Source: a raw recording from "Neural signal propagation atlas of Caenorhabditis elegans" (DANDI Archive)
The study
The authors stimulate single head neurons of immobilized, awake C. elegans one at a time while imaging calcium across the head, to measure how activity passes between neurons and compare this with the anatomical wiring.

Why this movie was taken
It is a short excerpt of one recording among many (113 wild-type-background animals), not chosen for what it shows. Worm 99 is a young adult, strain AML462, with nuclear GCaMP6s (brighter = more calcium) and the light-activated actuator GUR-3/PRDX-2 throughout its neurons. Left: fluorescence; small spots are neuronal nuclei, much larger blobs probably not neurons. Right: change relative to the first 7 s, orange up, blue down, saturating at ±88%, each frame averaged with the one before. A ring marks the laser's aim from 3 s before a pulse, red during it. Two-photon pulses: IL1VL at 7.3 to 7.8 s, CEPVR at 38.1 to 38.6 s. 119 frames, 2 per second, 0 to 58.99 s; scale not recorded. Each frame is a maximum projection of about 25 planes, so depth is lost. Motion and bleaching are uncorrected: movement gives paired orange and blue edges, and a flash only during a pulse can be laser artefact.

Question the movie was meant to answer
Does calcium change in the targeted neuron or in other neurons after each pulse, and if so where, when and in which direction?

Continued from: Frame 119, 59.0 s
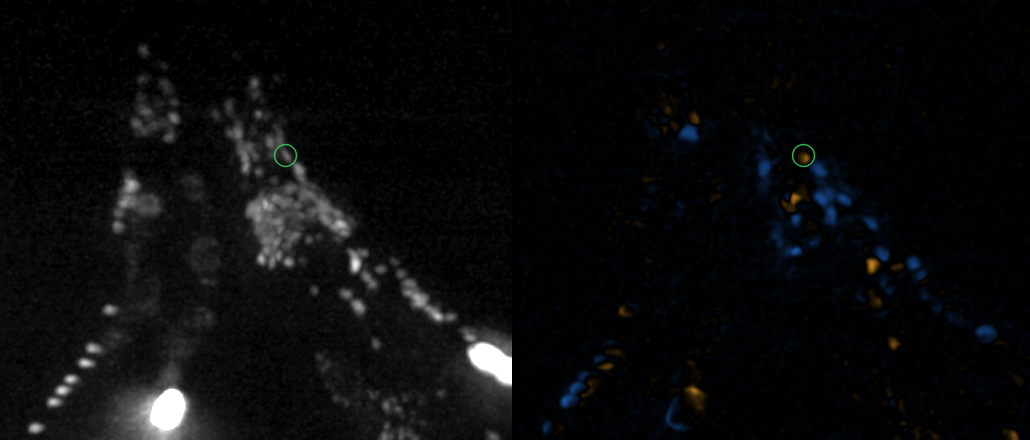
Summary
The worm's head neurons signal through graded potentials, synapses, gap junctions and peptides, and nuclear GCaMP6s reports the resulting calcium with a lag. GUR-3/PRDX-2 should let light depolarize one chosen neuron, so that later changes elsewhere might reveal transmission.

IL1VL brightened only around its pulse (7.5 to 8.0 s), then stayed flat. One central ganglion neuron fell by about a quarter just as IL1VL was pulsed and settled near half its starting signal. A few nuclei were already sinking; others joined one by one, including one in a separate cluster from about 8 s, until roughly a tenth of the nuclei were at least 20% down while the typical nucleus lost about 4%. Two nuclei rose: one in the posterior chain from about 15 s, to 50% above baseline, and a small isolated one from about 25 s. CEPVR flashed at 38.5 s, returned to baseline at once, then rose from about 42.5 s to a plateau near 75 to 80% and was still raised at 59 s. A neighbouring piece of body, perhaps the folded-back tail or another worm, shifted and relaxed repeatedly, but the head ganglia stayed in place.

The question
The movie answers this partly. IL1VL showed no calcium response; its flash vanished by 8.5 s and is probably laser light. CEPVR showed no prompt response, but its calcium increased from about four seconds after its pulse and stayed up for over 15 s. After 38 s of flat baseline this is probably a slow response to the light; other targets in companion recordings, such as AIYR, also climbed slowly after the flash. One trial cannot exclude spontaneous activity.

Elsewhere, the drop in one ganglion neuron at 7.5 to 8.0 s is the only well-timed change, a decrease that could be inhibition or loss of drive. Because IL1VL itself did not visibly respond, coincidence is at least as likely. The two rising nuclei began well before CEPVR's pulse, and no neuron clearly followed CEPVR. No change can be confidently assigned to transmission.

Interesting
1. CEPVR's calcium rose only about four seconds after its pulse and then held (42.5 to 59.0 s). It could be slow GUR-3/PRDX-2 signalling into tonic activity of a dopaminergic neuron, or spontaneous activation. Confidence is high for a calcium rise and moderate for a light trigger. Repeated pulses, sham pulses and animals lacking the actuator would separate these.

2. Neurons dimmed one after another and stayed near half their starting signal (7.5 to 59.0 s), the sharpest drop coinciding with IL1VL's pulse. This could be a slow shift in brain state, with or without a push from IL1VL. I am confident it is not uniform bleaching or sideways movement, moderately sure it is calcium, and unsure of any link to the pulse. A calcium-insensitive nuclear marker, and repeated pulses and shams, would test this.

3. A posterior-chain nucleus stayed bright beside a dim neighbour (17.5, 37.5 and 59.0 s) while both kept their places. They are probably two neurons with opposing activity. Confidence is moderate. Tracking both in three dimensions, identifying them, and silencing one while recording the other would test it.

